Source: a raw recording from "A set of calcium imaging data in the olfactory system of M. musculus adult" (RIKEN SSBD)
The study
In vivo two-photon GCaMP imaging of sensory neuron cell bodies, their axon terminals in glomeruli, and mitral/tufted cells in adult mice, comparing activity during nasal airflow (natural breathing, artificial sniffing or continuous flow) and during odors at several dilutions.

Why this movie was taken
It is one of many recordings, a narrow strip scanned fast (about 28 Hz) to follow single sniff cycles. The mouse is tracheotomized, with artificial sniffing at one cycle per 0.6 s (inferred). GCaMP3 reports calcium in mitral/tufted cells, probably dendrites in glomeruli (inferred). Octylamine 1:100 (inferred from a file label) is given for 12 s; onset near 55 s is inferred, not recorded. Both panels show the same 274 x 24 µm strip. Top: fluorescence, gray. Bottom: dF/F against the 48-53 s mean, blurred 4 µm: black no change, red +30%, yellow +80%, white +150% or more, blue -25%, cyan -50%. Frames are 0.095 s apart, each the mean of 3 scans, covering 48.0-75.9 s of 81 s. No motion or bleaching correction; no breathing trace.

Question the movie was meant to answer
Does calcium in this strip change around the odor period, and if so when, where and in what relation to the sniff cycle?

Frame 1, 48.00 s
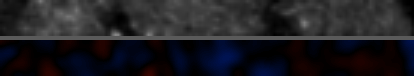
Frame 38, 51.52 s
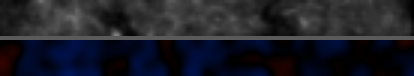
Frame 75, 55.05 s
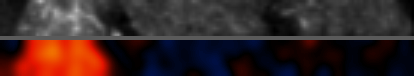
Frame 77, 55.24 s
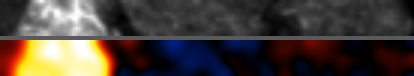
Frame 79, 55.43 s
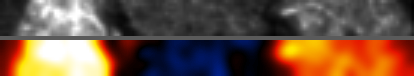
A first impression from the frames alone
Sniff phases of neighbouring glomeruli spread apart over the trial, ending with the first and third nearly alternating. Seen and measured in the notes: the first and middle are in step before odor. During odor the middle peaks about 0.1 s and the third about 0.2 s after the first. Afterwards the lags are about 0.23 s and 0.3 s, half a cycle. At the end the middle falls as the first peaks. Phase is uniform inside a territory and changes at its border. Established: mitral/tufted sniff phase can be shaped by input timing and by local inhibition. Inference: odor offset changes the phase relations rather than only reducing amplitude. This could arise from changed receptor input, mutual inhibition, or airflow and odor components with opposite phases.

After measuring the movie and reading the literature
Odor's apparent end resets timing between neighboring glomeruli
In 4 of 4 recordings of one strip of mouse olfactory bulb with one odor, two patches that pulsed together with clean-air sniffs were about 0.1 s apart late in the odor period and, when the odor apparently stopped, went within about one sniff to a lag of 0.2 s or more that did not return to either earlier value in the remaining 8 s of the clip.

First, what cannot be tested: there is no valve, airflow or blank record and no other odor; all four trials show apparently one field, probably one animal. Cause and generality are open.

With clean air the left and middle mitral/tufted territories, probably glomeruli, pulse together (lag 0.000-0.020 s in 4 of 4); the right has no usable rhythm. So the first reader's "in step" holds for two territories. Late in the odor the middle trails the left by about 0.1 s and the right by about 0.2 s, as reported. But the middle lag is larger early in odor and narrows, so the lags do not spread steadily.

About 12 s after onset, presumably at offset, the middle has one long interval (0.69-0.77 s) and resumes 0.6 s cycles. Its lag behind the left is 0.106-0.151 s greater, beyond the movie's own sham transitions in 4 of 4; the right's is 0.075-0.106 s greater, also 4 of 4 but close to the largest pooled sham. The left and right then nearly alternate. Lags widen a little more and do not return within the clip; what follows 75.9 s is unseen.

Could the processing have made this? Averaging three scans and fitting over a changing mean produced at most 0.031 s in a constant-phase simulation. The shift remains between windows of matched amplitude and similar mean, phase changes sharply at territory borders, and sniff-rate image movement is at most 0.05 um. The excerpt limits only how long the state is followed.

Against my reading: the right-middle lag change exceeds sham in only 2 of 4, so independent movement of those two is not established. An extrapolated clock says the left stayed within 0.014 s while the others moved, but a pacer slip with a left-only change would look the same. The left also wavers around offset. At least one glomerulus-specific change is still required, because a common slip changes no lag.

So the phase-relation inference is supported, if the step is offset. Mechanism is inferred only. Drive persists, with calcium about 1.9-3.2 times baseline, and I favor altered receptor input; the nearest opened paper finds M/T timing largely inherited from excitatory input (PMC8059884). The right imposing the left's rhythm by inhibition is disfavored: the left fades in 4 of 4 as the right ends stronger in 4 of 4. Inhibition delaying the others, altered flow and residual odor remain possible.

Left as new is the post-offset relative phase state, not described in passages I read. The probable source paper could not be opened and may show it.

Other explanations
1. Pacer slip at valve closure of about 0.1 s plus a G1-only phase change (0.1). A common slip alone cannot change G2-G1 or G3-G1, so some glomerulus-specific change remains; but because G3-G2 is not beyond sham in 2 of 4 movies, G2 and G3 could have moved together with the clock while G1 shifted back. Needs the sniff trace. A changed flow waveform is also open.
2. Bulbar lateral inhibition (0.2). For: G1 and G3 end near antiphase. Against G3 imposing G1's rhythm: G1 amplitude fades in 4 of 4 while G3's ends higher than at 69 s in 4 of 4, and G1's clock phase is nearly unchanged. Inhibition delaying G2/G3 is not excluded.
3. Residual odor sampled at another part of the sniff (0.2), e.g. clean inhaled air diluting adsorbed amine. Overlaps the favored class; does not by itself explain G1.
4. Indicator kinetics, saturation or waveform (<0.05): tau 0.1 to 0.5 s gives about 0.055 s (calculation); shift persists at matched amplitude.
5. Averaging, fitting leakage, motion, neuropil mixing or noise (<0.02): simulation <=0.031 s; sharp phase borders; motion <=0.05 um.

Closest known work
- Nearest opened: PMC8059884 (passages). Same: glomerulus- and odorant-specific timing of drive to M/T cells, some responses returning slowly after offset. Left as new: a fast change in relative sniff phase between neighbors after offset, which the passages read do not describe.
- Nearest overall, not opened: Iwata et al. 2017 (no PMC copy found); may already show this. PMC13116878 (opened) cites it only for airflow responses.
- PMC3610170 (passages opened): M/T glomerular imaging with sniff trace; apparent offset responses explained by sniff bursts in awake mice. Here the rhythm stays at 0.6 s.
- PMC6397952 (passages opened): M/T cells signal concentration decrements, read from spike count, not phase.
- PMC3027679 (passages opened): nasal flow rate reshapes responses; supports the flow rival.
- PMC3578271 (abstract only): juxtaglomerular neurons code offset; not M/T sniff phase.
- PMC6597857, PMC8578712, PMC12236928 (keyword reads): no relevant match on offset phase.

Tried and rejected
Rejected explanations and claims:
- Steady spreading: lags narrow in odor, then step.
- All three in step before odor: only G1 and G2.
- Saturation: G1 up to 6-7% clipped pixels in its worst frame; excluded from fits.
- Leakage or averaging: constant-phase simulation gives <=0.031 s.
- Amplitude/mean dependence: rejected for the step, not for G2's early drift.
- Motion or spliced frames: not found.

Measurements against my reading:
- G3-G2 change within own sham in 2 of 4; my first report used it as evidence against a pacer slip, now withdrawn.
- G3-G1 only narrowly above the pooled sham maximum (0.075 versus 0.068).
- G1 is not fixed: it is transiently later around offset (sliding fit) and drifts about 0.045 s earlier in _7 by the end.
- Lags keep widening after the step.
- G1's missing peak is absent in _7.

